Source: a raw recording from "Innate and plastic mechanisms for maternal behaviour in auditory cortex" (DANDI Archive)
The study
The authors image calcium in excitatory or inhibitory neurons of the auditory cortex of female mice while playing pure tones, recorded pup distress calls, and calls morphed to be faster or slower. Virgin females can learn to retrieve isolated pups while co-housed with a mother and litter. The study asks how much of the cortex's sensitivity to pup calls is innate, and how experience and oxytocin shape it.

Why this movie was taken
It is one of many recordings made to compare responses across cells, sounds and stages (baseline, first retrieval, 24 hours later). This co-housed virgin (C57BL/6), tested for retrieval every 12 hours, had just begun to retrieve. Two-photon imaging in vivo of a calcium indicator (type not recorded) in inhibitory neurons; a cell brightens as calcium rises with firing. One grey panel. Tempo-morphed pup calls (changed interval between syllables) were played, but sound times are not stored, so no change can be tied to a sound. Excerpt of 59.14 s, 232 frames at about 3.9 per second, from raw frames 1278-1511 of 2020. Running mean of 3 frames (0.8 s) blurs fast changes; lightly smoothed, fixed contrast, no correction of motion or bleaching. Scale not recorded; the picture may be rotated or mirrored. Not chosen for its content; it may be uneventful.

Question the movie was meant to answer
Do inhibitory neurons change their activity while tempo-morphed pup calls are played at this stage, and which cells, when and how strongly?

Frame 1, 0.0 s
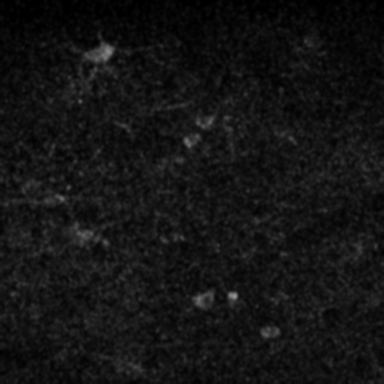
The inhibitory neurons of this cohoused female's auditory cortex are sparsely labelled, as expected where interneurons are a minority of cortical cells, roughly a fifth or less in other work. About half a dozen somata stand out clearly, with fainter ones between them. The brightest cell, near one edge, sends several dendrites from an angular, multipolar body. The close pair near the middle and the cells on the opposite side have brighter rims around darker centres, which suggests an indicator held mostly in the cytoplasm and out of the nucleus. Thin threads are stretches of dendrite or axon crossing the focal plane, and the dim haze is probably out-of-focus neuropil.

These neurons release GABA onto excitatory cells and one another, shaping the timing and gain of sound responses. Spikes open voltage-gated calcium channels, so calcium rises quickly and clears over about a second or more. The experiment asks whether calls with altered syllable intervals engage this inhibition just as retrieval has begun.

At this moment most cells look dim and no soma is clearly flaring. One frame cannot separate firing from indicator expression or depth, so the bright multipolar cell may be active or simply well filled; later frames must decide.

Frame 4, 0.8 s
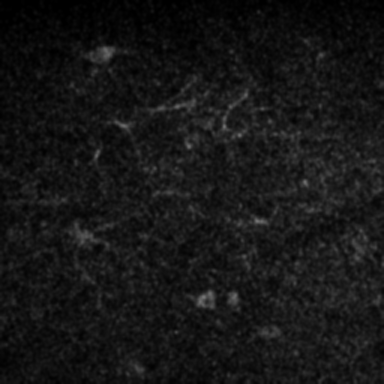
The brain has probably moved along the depth axis, bringing a slightly different layer of the inhibitory network into focus, so this is not clear evidence of a change in firing. The close pair of somata near the middle fades while a curved, beaded neurite sharpens beside it, and other stretches of dendrite or axon emerge across the tissue. The multipolar cell dims and loses its lower dendrites from view, while the small round cell next to the lower soma broadens as it dims; a fall in calcium would not by itself change a cell's outline this way. Breathing or a postural shift could cause such movement. The build-up over about half a second may be a quicker shift smeared by the averaging.

Calcium entering dendrites could brighten some of these neurites, but it would not explain new cell profiles appearing while others fade. The multipolar cell's brightness therefore depends at least partly on depth, and its dimming cannot be read as reduced firing.

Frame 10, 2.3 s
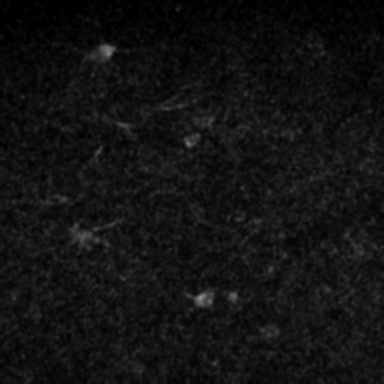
The cortex appears to carry on a little farther in depth and then settle back, so most of this interval again reflects brain movement rather than firing. The curved, beaded neurite is clearest until about 1.0 s, breaks up by 1.3 s and is lost by 1.5 s. Just after it, a thick branch point with a curving process and the star-shaped cell's long descending dendrite are at their sharpest, at 1.0-1.3 s, before they too fade; the plane probably swept through one layer of processes into the next. One of the close pair near the middle then regains its rim around a darker centre, and its fainter partner follows by about 2 s. This trade of neurites for somata, the reverse of the earlier change, strengthens the movement explanation.

Other interneurons change in parts: the star-shaped cell sharpens another dendrite as its descending one goes, and the lower soma shows a short process as its body brightens. Firing could add to that soma's brightening, but a newly visible process suggests it is mainly better focused. The surrounding haze also dims, perhaps from less neuropil calcium or simply the new depth. No cell yet shows a calcium rise separable from movement.

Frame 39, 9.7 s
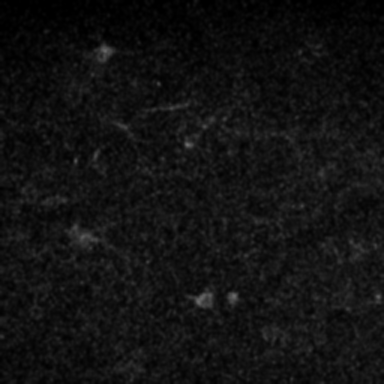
The best candidate so far for a calcium rise is in the small round interneuron beside the lower soma. It brightens at 6.1 s with little change in outline, then is dimmer by 7.2 s, as expected if a short burst of spikes let calcium in and the cell then cleared it. A fainter soma farther along on the same side brightens with it, while the larger lower soma changes little, so this is not a uniform gain across neighbours. However, a dendrite of the star-shaped cell and a separate neurite sharpen at the same moment, so a brief depth shift could explain all of it.

Movement clearly continues. By 9.7 s the close pair near the middle has shrunk to a small spot and an oblique streak, and the fainter lower soma has blurred. The multipolar cell is not steady either: it fades by more than a third around 9 s, then recovers by 9.7 s with a darker centre, probably its nucleus. Gaining a nucleus as it brightens suggests that a different slice of the cell has come into focus, so this swing cannot be read as firing.

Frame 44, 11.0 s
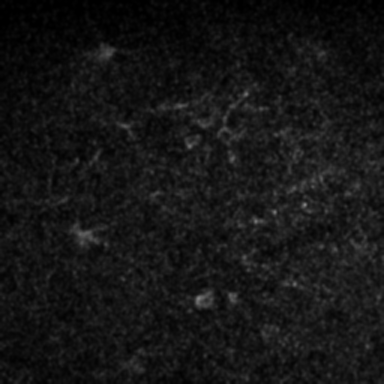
The cortex is probably moving in depth again, carrying the focal plane through different parts of the same interneurons, so there is still no clear firing response. The close pair near the middle passes from a spot and a streak to rims around darker centres by about 10.5 s. What looks like the same curved, beaded neurite seen near 1 s then emerges at 10.8 s and is sharp by 11.0 s. Pair first and neurite second is the same order as in the first second, suggesting that the two lie at neighbouring depths and that the tissue is repeating the same excursion.

Elsewhere, the multipolar cell blurs and loses its dark centre, the lower soma gains one as its side process fades, and the star-shaped cell's dendrites sharpen.

Beyond the neurite, small puncta, an oblique fibre and the surrounding haze brighten together from about 10.5 s. The puncta could be axonal boutons or dendrites cut in cross-section; local neuropil calcium may contribute, but tilted tissue movement would produce the same regional change.

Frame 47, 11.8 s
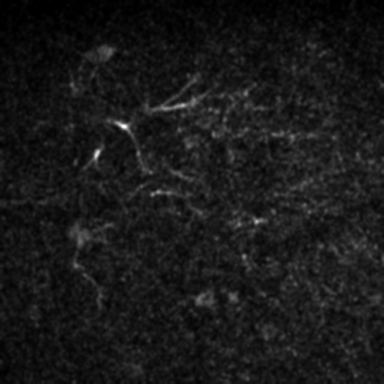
The cortex has probably kept moving in the same direction past the layer of the curved neurite, and the focal plane now cuts through a layer rich in interneuron processes. The neurite is still sharp at 11.3 s but breaks up by 11.8 s, while the close pair lose their rims and the lower soma blurs. Over the same half second a forked dendrite, a thick branch point with a long curving process, and several short segments emerge and sharpen. A beaded horizontal fibre, perhaps an axon with boutons, appears past the pair.

Known cells gain dendrites as their bodies go soft: the star-shaped cell regains a long, winding descending process, and the multipolar cell shows two lower branches. Firing alone would not defocus the somata while revealing their processes. Calcium could add to the brightest segments, including the branch point, but with their parent somata unidentified, this cannot be counted as an interneuron response.

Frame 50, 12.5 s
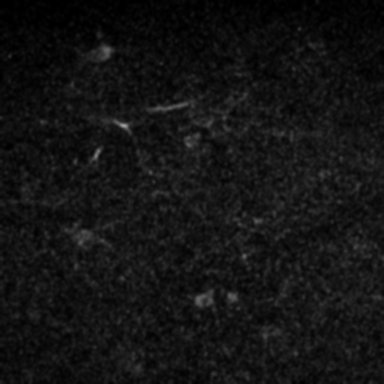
The cortex has probably shifted back out of the process-rich layer toward one holding more cell bodies, so the broad dimming is not evidence that these interneurons fell silent. Little changes until 12.0 s. By 12.5 s the forked dendrite has lost one arm, the long curving process below the branch point has nearly vanished, and the beaded fibre and puncta have faded. The branch point and the thicker arm last longest, as expected if thick segments span more depth.

Meanwhile the lower soma regains a rim around a darker centre and one of the middle pair begins to do so, while the star-shaped and multipolar cells lose their descending dendrites. Calcium clearing could dim the processes, but not restore those outlines. The curved, beaded neurite does not reappear, so the return may have been too quick to show that layer, or taken a different path. The small round cell stays nearly steady, giving no sign of a new response.

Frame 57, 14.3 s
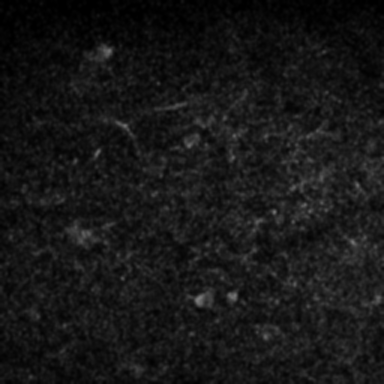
The haze of fine processes brightens again, but it does so as it did in the two earlier depth shifts, so movement is a better explanation than a calcium wave in the neuropil. The tissue is dim through 13.3 s; by 13.8 s haze and fine puncta rise, growing through 14.1 s and staying up at 14.3 s. The rise reaches most of the field and is strongest on one side, where the haze comes up by about half, to much the same level as near 1 s and 11.5 s. Calcium entering many small axons and dendrites together could add to it. However, a forked process emerges there too, and a tilted plane would favour the same side each time. An oblique strip stays dark within the brighter haze, perhaps a blood vessel or its shadow, which holds no indicator.

Known interneurons also change in outline: one of the middle pair regains a clear rim, the star-shaped cell loses its side dendrite, and the branch point dims before its curving process returns. The lower soma fills in and brightens on one side, but without its dark centre this may be a different slice. The small round cell again changes little, so no somatic response is established.

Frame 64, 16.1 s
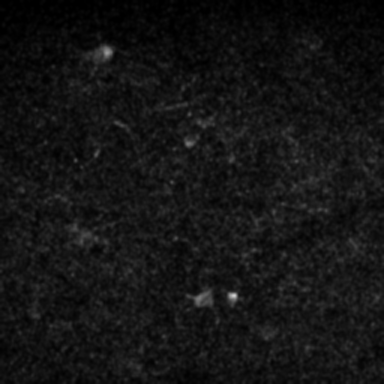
The small round interneuron beside the lower soma probably shows a calcium rise, the strongest somatic candidate so far and its second after 6.1 s. It begins to brighten by 14.8 s, is more than twice its earlier brightness from 15.4 to 15.9 s, and is slightly dimmer by 16.1 s, while keeping a compact outline. A short run of spikes could produce this rise and slower clearance. The larger soma next to it brightens far less, by about a third, and the surrounding haze falls, which argues against a shared gain in signal.

Movement still prevents certainty, because a small body brightens when centred in focus. The large soma regains its side process, the curving process below the branch point is lost by 15.4 s, and one of the middle pair shrinks. The multipolar cell brightens modestly as its shape changes.

The regional neuropil glow lasts until about 14.8 s, then fades as some puncta give way to a beaded fibre, probably an axon. Calcium clearance could contribute, but the change in structures favours a shift in depth.

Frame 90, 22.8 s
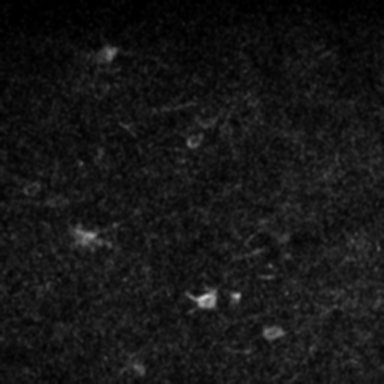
The larger lower interneuron brightens twice, but the first rise is shared by so many cells that a common cause, depth or arousal, is as likely as a burst of its own. It reaches about two and a half times its 18.9 s level at 20.2 s, while the small round cell, the fainter soma farther along and the star-shaped cell all roughly double. The star-shaped cell's dendrites snap into focus at the same moment, which favours movement. By 21.5 s the larger, small and star-shaped cells have dropped again. Arousal is a real alternative: in visual cortex, locomotion can raise activity in several interneuron classes (PMC5030095), and it also displaces the imaging plane (PMC7318612), so the two may coincide.

The second rise, from 22 s to 22.8 s, looks more specific. The larger cell becomes brighter while its body and side process keep much the same shape and the farther soma stays steady. Even so, the tissue slips sideways just then, one of the middle pair regains its rim, a ring-shaped soma reappears near the edge, and new neurites emerge.

Earlier, the small cell had lost much of its signal by 16.4 s, which fits calcium clearing. The multipolar cell instead brightened until about 17.5 s and then faded; its lower dendrites came and went with it, so depth probably explains that swing.

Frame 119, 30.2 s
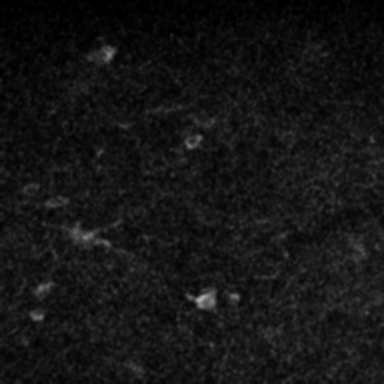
The larger lower interneuron very probably goes through two calcium rises in succession, now the strongest somatic candidate. It climbs to a first maximum near 24.6 s, falls back by roughly a quarter at 25.6-26.1 s, climbs higher until about 28 s, then drops to well under half by 30.2 s. Two bursts of spikes with only partial clearance between them would give this course. Its angular body and side process keep nearly the same outline, and the structures around it largely match between 28.2 and 30.2 s, so a change of depth is a poor explanation for so deep a fall.

The star-shaped cell follows a similar course more weakly: bright near 24-25 s, dimmer at 26 s, bright again at 27-28 s and dim by 29.7 s. The two may share an input. The small round neighbour stays low as the larger cell climbs from 25.6 to 26.6 s and brightens briefly at 27.1-27.6 s, so it is less tightly tied to them.

Depth still contributes. The multipolar cell is bright near 24 s, and the fainter soma farther along fades from 24.1 s. The forked process returns at 24.1 s and then goes, and two small somata appear below the star-shaped cell, one by 24.1 s and the other clear by 27.6 s.

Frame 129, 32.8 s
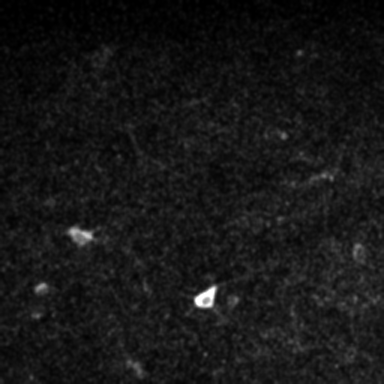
The larger lower interneuron probably undergoes a strong calcium rise, although it starts just as the cortex makes a large and lasting shift in depth. At 31.2 s the cell is at its dimmest of this interval, the star-shaped cell is dim too and fine processes sharpen, so the low starting point may partly reflect an excursion into the process layer. The cell then flares, to about four times that level by 32.3 s, and remains bright through 32.8 s. A burst of spikes opening calcium channels could produce so steep a climb, with continued firing or slow clearance holding it up. Its nucleus stays darker than the bright cytoplasm.

Depth alone is a poor explanation for the whole rise: at 32.0-32.3 s the star-shaped cell shows nearly the same dendrites as at 30.7 s and the lower soma the same side process, yet that soma is more than twice as bright as at 30.7 s.

The shift itself is plain elsewhere. From 31.2 to 32.8 s the multipolar cell loses about two-thirds of its brightness, the middle pair disappears, and a ring-shaped soma emerges on the opposite side, all better explained by a new plane than by firing. A spindle-shaped soma above the star-shaped cell shows only briefly, near 32.0 s. By 32.8 s the star-shaped cell has lost its dendrites and the responding cell its side process.

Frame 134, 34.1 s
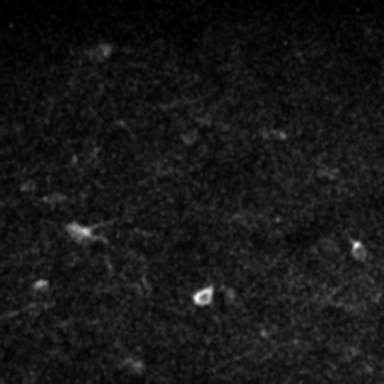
The larger lower interneuron is dimming after its strong rise, but calcium clearance and a moving focal plane cannot be separated here. It stays bright through 33.8 s, only a little below its maximum, then drops by about a fifth by 34.1 s while its darker nucleus remains visible. Slower firing would let pumps remove calcium faster than it enters. But its pointed side shortens and its outline shrinks by 34.1 s, so the plane has also moved toward a smaller slice of it.

The star-shaped cell shows that movement plainly: it regains two dendrites, one winding downward, by 34.1 s, while its small lower companion has gone by 33.0 s and a long fibre emerges beneath the remaining one. The small round neighbour blurs. An elongated soma with one bright end becomes clear beyond the middle pair at 33.3-33.8 s and is fainter by 34.1 s; such a brief visit is more likely passing focus than a calcium transient.

The ring-shaped soma on the opposite side brightens from 33.5 s, mainly at one pole, where a short process appears by 34.1 s. A calcium rise is possible, but a plane reaching the base of a dendrite explains this uneven gain better.

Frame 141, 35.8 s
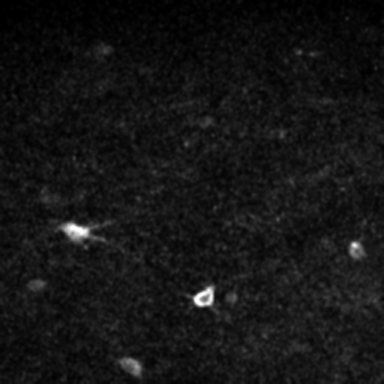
The star-shaped interneuron and the larger lower one probably both undergo a calcium rise, the first clear time these two flare together. A depth shift comes first: by 34.6-34.8 s the star-shaped cell loses its dendrites and the lower soma becomes rounder and dimmer. By 35.3 s both recover much of their earlier shape, and by 35.8 s each is well above its 34.1 s level, the star-shaped cell about twofold. Renewed spiking could do this, perhaps driven by shared excitatory input or a change in arousal.

The rise is not general: the small round neighbour barely changes, the star-shaped cell's companion fades, and the ring-shaped soma keeps its bright pole but loses the process from it. However, the slice is not identical, since the winding dendrite is still missing. The soma near the lower edge also becomes better outlined and about twice as bright as at 34.1-34.3 s, so focus may add to the gain.

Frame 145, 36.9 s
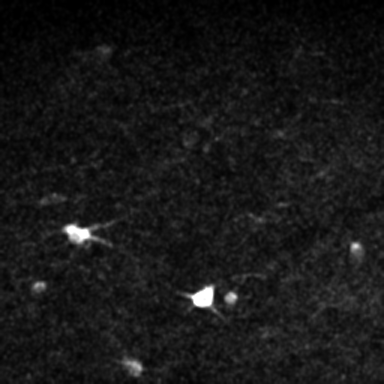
The larger lower interneuron probably continues its calcium rise and reaches its brightest level yet, implying that it is still firing or that calcium is entering faster than it is cleared. It brightens steadily while its angular outline holds, and its dark centre shrinks from 36.4 s until it disappears by 36.9 s. The plane may have slid off the nucleus into cytoplasm; glare from the bright rim, or calcium spreading into a nucleus holding a little indicator, could also fill it. The display is saturated there, so the peak cannot be measured.

The star-shaped cell also brightens further, supporting joint activity. The small round neighbour now joins, about four times brighter by 36.9 s as a compact body, and the star-shaped cell's companion nearly doubles. Several cells therefore rise together, perhaps through shared excitation or arousal.

A shared change of focus would give the same synchrony, and movement is evident: the larger cell's processes lengthen, a curved neurite emerges near the small cell, and the lower-edge soma changes outline. The ring-shaped soma keeps its bright pole as its body fades, so the gain is not uniform across the field.

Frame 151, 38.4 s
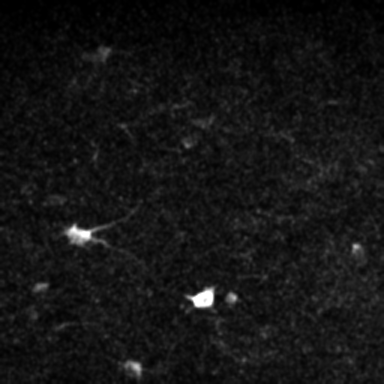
The larger lower interneuron holds high calcium for at least another second, implying continued firing or slow clearance after a strong burst. Its body stays saturated from 36.9 to 37.9 s in nearly the same outline even as its lower process fades and returns, so no single focal slice accounts for the brightness. A small dark centre returns at 38.1-38.4 s, perhaps because calcium has begun to fall and the nucleus is less masked, or because the plane has moved back into it.

The star-shaped cell has probably passed its peak: it dims a little by 37.1 s, stays bright, then softens by 38.4 s. The small round neighbour is also dimmer by then, so the joint rise may be ending.

The late dimming coincides with movement, however. The star-shaped cell's upper dendrite lengthens while its winding descending branch, faintly visible at 37.4-37.9 s, loses its far end. From 38.1 s the ring-shaped soma's bright pole fades, a compact spot sharpens at the middle pair, and new neurites emerge.

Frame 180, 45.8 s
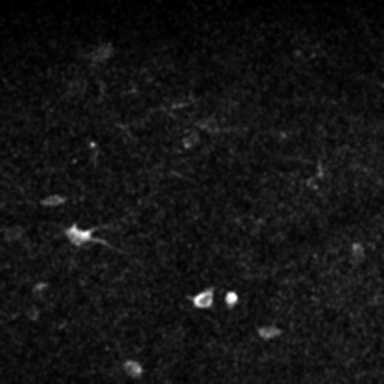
The small round interneuron probably undergoes its strongest and longest calcium rise so far: it is dim through 39.7 s, bright by 41.0 s and still bright at 45.8 s. Holding calcium up for nearly five seconds suggests repeated or sustained firing, since a single brief burst would normally clear sooner. Its body stays compact while other structures come and go, so one lucky focal slice is a poor explanation.

The larger neighbour and the star-shaped cell instead share a course. Both dip near 39.4 s, recover, peak near 42.5-43 s, and then decline until the larger cell's dark nucleus is wide open at 45.8 s. Calcium clearing probably contributes to that fall. The small cell, which stays much brighter, diverges from them in the second half, though saturation may hide a milder decline.

The peak near 43 s is also shared by fainter cells. A spindle-shaped soma above the star-shaped cell and the soma beyond the small cell become clear, and one of the middle pair brightens several-fold with a bright pole, then fades by 45 s. Brief shared drive could do this, but so many cells sharpening at once equally fits a better-centred plane. The shrinking of the star-shaped cell's upper dendrite after 43.3 s shows that movement continues.

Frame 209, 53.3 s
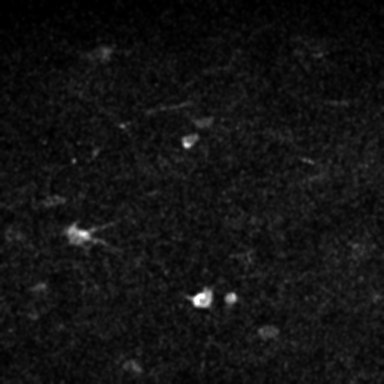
The small round interneuron keeps its calcium high in repeated pulses before it finally declines. It is near saturation at 47-49 s, dips at 50.4-50.7 s, rebounds almost to its earlier level by 51.5 s, and only then falls to about half by 53.3 s, its body compact throughout. Another run of spikes at about 51 s would explain the rebound; slowing or stopped firing afterward would let pumps win over entry.

The larger neighbour dims at 46.6 s to well under half its level near 43 s while most surrounding structures match, so falling calcium is likely. It doubles again by 48.1-48.6 s, eases to 50.4 s and partly refills around its shrunken nucleus by 52.7-53.3 s. The star-shaped cell follows the dip, rise and easing closely, and the spindle-shaped soma, the one farther along and one of the middle pair also brighten at about 48 s. A renewed burst shared by several interneurons is possible, but the side process and other outlines sharpen together, so better focus probably contributes.

Depth movement probably explains much of the end. From 49 s to 53.3 s the spindle-shaped, lower-edge and farther somata fade together, and from 52.2 s the middle pair re-emerge, one with a bright pole. The star-shaped cell's long upper dendrite, best seen at 47.1 s, has also shortened.

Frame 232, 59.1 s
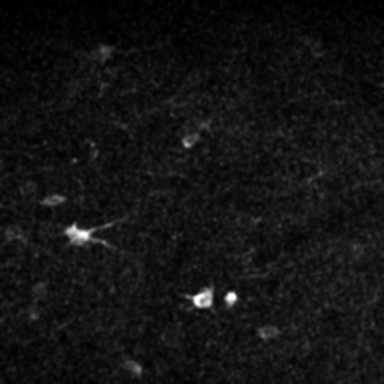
The small round interneuron probably begins another calcium rise as the excerpt ends. It stays dim through 55.3 s, flickers slightly at 56.3 s, then brightens by 58.1 s and further by 59.1 s while its body stays compact. Renewed firing fits, because its larger neighbour shows no matching climb: that cell dims by 54.3 s, fluctuates, and ends with its dark nucleus still visible.

The star-shaped cell is dim at 54.3 s and 56.3 s but much brighter by 57.1 s, and mostly stays so. Spiking could raise its calcium, but its upper dendrite also lengthens and the middle pair nearly vanish at 57.1 s before partly returning, so depth contributes. The spindle-shaped soma sharpens into a rim, peaking at 58.1 s; better focus or a brief response could explain it.

Overall, the two lower interneurons give the best evidence of changing activity, often on separate courses. Without sound times, none of it can be assigned to pup calls rather than spontaneous firing or arousal.

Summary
Inhibitory neurons release GABA onto excitatory cells and one another, setting the gain and timing of sound responses. When they fire, calcium enters through voltage-gated channels and is then pumped out, so the indicator reports recent firing slowly and indirectly.

Through about 14 s, brain movement in depth dominated: somata blurred as neurites sharpened, near 1 s and most clearly at 11.8 s, and no firing response was secure. The small round interneuron then probably showed a brief calcium rise at 14.8-16.1 s. At 20 s several cells brightened together as dendrites came into focus. The larger lower neighbour had two maxima, near 24.6 and 28 s, flared at 31.5-32.8 s, and reached its brightest, heavily saturated level at 36.9-37.9 s. The star-shaped cell brightened with it, clearly from 35.3 s, and the small cell joined at 36.4 s. The small cell later stayed high from about 41 to 49 s, dipped, rebounded at 51.5 s, was low by 55 s, and rose again at 58.1-59.1 s, when the larger cell showed no matching climb. The plane changed lastingly near 22 s, at 31.5-32.8 s and near 36 s, and some rises coincide with these shifts, so their sizes are uncertain.

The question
The movie answers this partly. Two neighbouring lower interneurons very probably changed activity, and the star-shaped cell probably did. The larger lower cell is strongest: at 28.2 versus 30.2 s, and near 43 versus 46.6 s, its brightness differs more than twofold while its surroundings largely match. The small cell likewise differs about threefold between 42.8 and 55 s in similar surroundings. In another recording of the same field from this session stage, with a steadier plane, the same three cells again rise and fall several-fold, which supports real activity. The other cells cannot be separated from focus changes; the multipolar cell's lasting dimming at 31.2-32.8 s, for example, comes as the middle pair vanishes and a new soma appears. Strength is only relative, because of movement and saturation. Without sound times, the movie cannot show that any rise was evoked by pup calls, tuned to tempo, or changed by learning to retrieve.

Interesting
1. The larger lower cell and the star-shaped cell, some way apart, rise and fall together (correlation about 0.8 once slow trends are removed, here and in the steadier recording). The small cell, next to the larger one, follows it less closely. The first two may share inputs or class, or both follow arousal; in visual cortex, locomotion raises activity in several interneuron classes (PMC5030095) but also shifts the imaging plane (PMC7318612). Confidence is moderate for the pairing, low for its cause. Motion-corrected volume imaging with pupil and running tracking, then subtype staining, would test this.

2. Calcium stays high for several seconds in the larger cell (35.8-38.4 s) and the small one (41-49 s). This could mean sustained firing, repeated bursts or slow clearance by strong buffering; the small cell's dip and rebound near 51 s favours repeated bursts. Confidence is moderate that the rises last, low on the cause. Simultaneous cell-attached recording and imaging would separate these.

3. The larger cell's dark nucleus disappears at 36.9 s and is visible again from 38.1 s. Calcium may have reached a nucleus holding some indicator, but saturation, glare or a shifted plane is more likely. Confidence in nuclear entry is low. A nucleus-targeted indicator with a static second label, imaged in volumes at unsaturated range, would decide.

